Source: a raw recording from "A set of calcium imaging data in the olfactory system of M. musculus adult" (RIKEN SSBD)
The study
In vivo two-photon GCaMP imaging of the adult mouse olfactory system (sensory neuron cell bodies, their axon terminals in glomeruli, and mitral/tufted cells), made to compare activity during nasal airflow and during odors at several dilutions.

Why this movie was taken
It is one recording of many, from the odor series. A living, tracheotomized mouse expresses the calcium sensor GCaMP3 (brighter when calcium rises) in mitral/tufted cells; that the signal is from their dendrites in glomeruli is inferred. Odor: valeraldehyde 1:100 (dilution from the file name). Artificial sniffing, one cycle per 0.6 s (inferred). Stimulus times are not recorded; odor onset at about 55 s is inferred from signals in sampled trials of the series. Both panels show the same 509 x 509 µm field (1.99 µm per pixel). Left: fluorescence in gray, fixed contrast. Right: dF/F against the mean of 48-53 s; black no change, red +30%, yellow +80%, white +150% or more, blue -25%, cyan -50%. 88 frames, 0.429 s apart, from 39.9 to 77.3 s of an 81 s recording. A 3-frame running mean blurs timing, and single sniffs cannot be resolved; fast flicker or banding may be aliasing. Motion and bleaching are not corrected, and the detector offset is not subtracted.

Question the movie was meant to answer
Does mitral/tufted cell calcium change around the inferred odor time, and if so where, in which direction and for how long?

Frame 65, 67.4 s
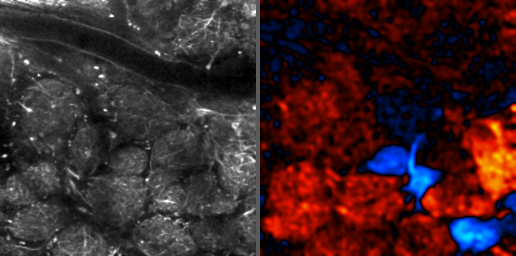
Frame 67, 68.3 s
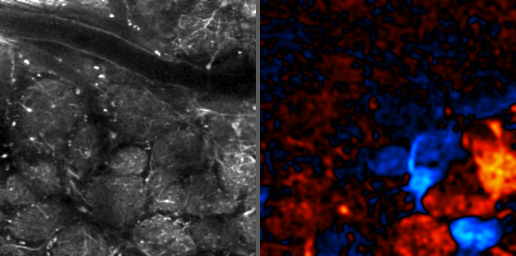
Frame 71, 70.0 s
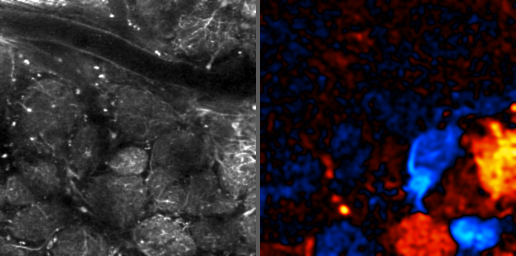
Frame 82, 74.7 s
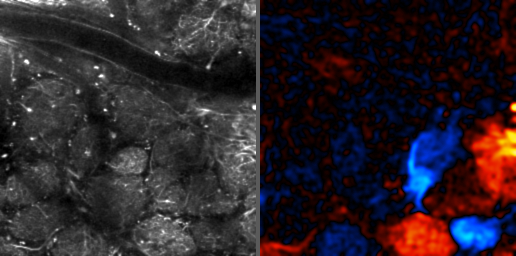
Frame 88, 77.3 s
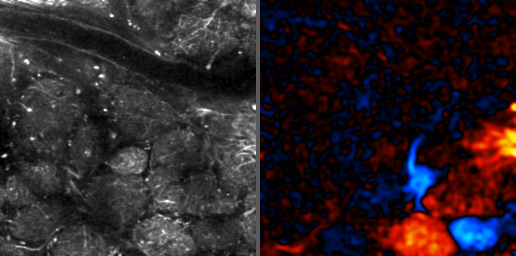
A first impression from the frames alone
Late excitation surges after the collapse and outlasts the main response. Seen: the strip falls to about +15% at 68.3 s, then rises to +75-85% and is still near +70% at 77.3 s, while the adjoining main body fades from about +65% to +15%. Slow clearance cannot produce a new rise. The summary reports that the surge recurs in the other two trials. Inference: a true off-response, disinhibition after neighbouring glomeruli fall silent, or a long-latency input. The second excitation lasts at least 9 s, which is more sustained than a simple rebound burst would suggest.

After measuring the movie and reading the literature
Some smell-response branches brighten again late
In three of three recordings from one view of a mouse's smell centre, a small fan of nerve-cell branches lit up at the start of a smell response, dimmed without going dark, and brightened again about 13 seconds later for at least 8 seconds while most of the view had dimmed; whether the smell's removal caused this is untested.

What cannot be settled comes first. Valve times, blanks and varied odor durations are missing, so whether odor removal causes the late surge is untested. Its delay from onset is as constant (13.3-13.4 s) as its delay from the neighbour's collapse (1.3-1.4 s).

What is seen is firm. In 3 of 3 trials of one field, mitral/tufted processes at the right edge brighten at onset, dim, fall with most of the field, and brighten again. In the main movie the sequence is +202% at onset, +23% at 68.3 s, +109% at 71-75 s and +98% after 76 s. The rise is about thirty times baseline noise. The neighbouring body shows only a small bump and fades to +29%. The second excitation outlasts it until the film ends, though it never regains the onset peak.

The "strip" is a fan of fine processes converging on the edge, probably continuing out of view. All 12 spots chosen for a late rise also responded at onset in each trial. The late pixel pattern resembles the onset pattern even after controlling for resting brightness (0.75-0.82, against 0.31-0.42 for mid-odor). One set of dendrites firing twice is the simplest reading, but overlapping early and late processes cannot be excluded. Against my first reading, 0 of 12 spots were at baseline mid-odor, so they were weaker, not silenced.

Could the processing have made it? The 3-frame mean blurs timing by about a second but cannot create a nine-second rise. A one-pixel shift changes the signal by at most 1.6%, and drift was under half a pixel. I measured the gray panel, so the dF/F colour scale is not involved. Spatial blur could mix neighbours, but scaled bleed-through predicts +23% where +108% is seen. The excerpt ends at 77.3 s, so the duration is a minimum.

An offset response is best supported, at about 0.6: 118-131 of 160 tiles fall together near 67-68.3 s, which I infer is odor removal. Release from inhibition, refiring as strong odor thins, and a fixed delay all remain open. The surge is not unique: 14-16 of 160 tiles also rise.

The record has no paper text, and the paper was not found. Sustained post-odor responses in mouse mitral/tufted dendrites are already published (PMC13066794, opened), with largely separate ON and OFF ensembles. What is left as new is one fan with similar onset and late patterns: a small new case of a known kind.

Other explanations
1. Concentration window (about 0.2): strongest at low or intermediate odor, reduced at high odor, re-excited as residual odor thins. For: onset and late patterns alike, high 1:100 dose. Against: trough before the return; still +61% mid-odor. Needs a dose series; untested. It is also offset-linked, so it overlaps the 0.6.
2. Disinhibition by the silenced neighbouring glomerulus specifically (about 0.15, within the 0.6): timing fits, but 118-131 of 160 tiles fall together; no causal test.
3. Fixed long delay from onset (about 0.2): timing fits equally well; only coincidence with the field-wide fall speaks against it.
4. Airflow or breathing change (about 0.1): 14-16 of 160 tiles rise above 4 SD, most do not; unit-specific airflow sensitivity is not excluded.
5. Two overlapping sets of processes, one firing early and one late, within the same pixels (about 0.2 as to "same processes", compatible with any cause above): 2 µm pixels and 4 µm blur cannot exclude it.
6. Slow calcium clearance: excluded by the new rise in 3 of 3.
7. Motion, edge, bleaching or display scaling: excluded as main cause. Out-of-plane motion is not measured directly; edge tissue above and below does not show the rise.
8. Spontaneous activity: unlikely, same time in 3 of 3 and flat before odor.

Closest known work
Nearest: PMC13066794 (opened in passages; iScience 2026). Two-photon imaging of mitral/tufted dendrites in glomeruli; post-odor (OFF) responses lasting seconds or longer, anticorrelated with ON; release of odor-evoked inhibition proposed. Same: cell class, compartment, method, sustained post-odor excitation. Differs: awake, GCaMP6f, 5 s odor, nearly exclusive ON and OFF ensembles. Left as new: one fan, in 3 of 3 trials, with like onset and late pixel patterns. That is a detail, not a contradiction of a population result.
PMC4219419 (opened in passages): mitral cells occasionally show off-responses; none in almost 1000 tufted cell-odor pairs. Cell bodies, not dendrites.
PMC3578271 (opened in passages): juxtaglomerular OFF cells whose latency follows odor duration, the test missing here. Different cell type, transient.
PMC8059884 (opened in passages): diverse glutamate and calcium dynamics in mitral/tufted dendrites, including slow returns after offset; cites persistent discharge (Matsumoto 2009) and odor afterimage (Patterson 2013), neither opened (PMC3761593 unavailable).
PMC3610170 (opened in passages): sniff bursts can produce apparent offset responses in awake mice; artificial sniffing makes that less likely here.
PMC6397952 (abstract opening only): mitral/tufted cells selective for concentration increments or decrements.

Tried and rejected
Rejected as causes: shift and edge effects, duplicate frames (17), saturation (6), bleed-through of the main body (scaled trace predicts +23%, observed +108% at 73 s onward), resting brightness as the source of the onset-late resemblance.
Failed or came out against: trial-to-trial timing did not separate onset from offset locking, since onset shifts by 0.2 s and collapse and rise by about 0.3 s (17). My first claim that the fan is shut down mid-odor failed: 0 of 12 spots at baseline (28). The neighbour's causal role cannot be tested with three trials.

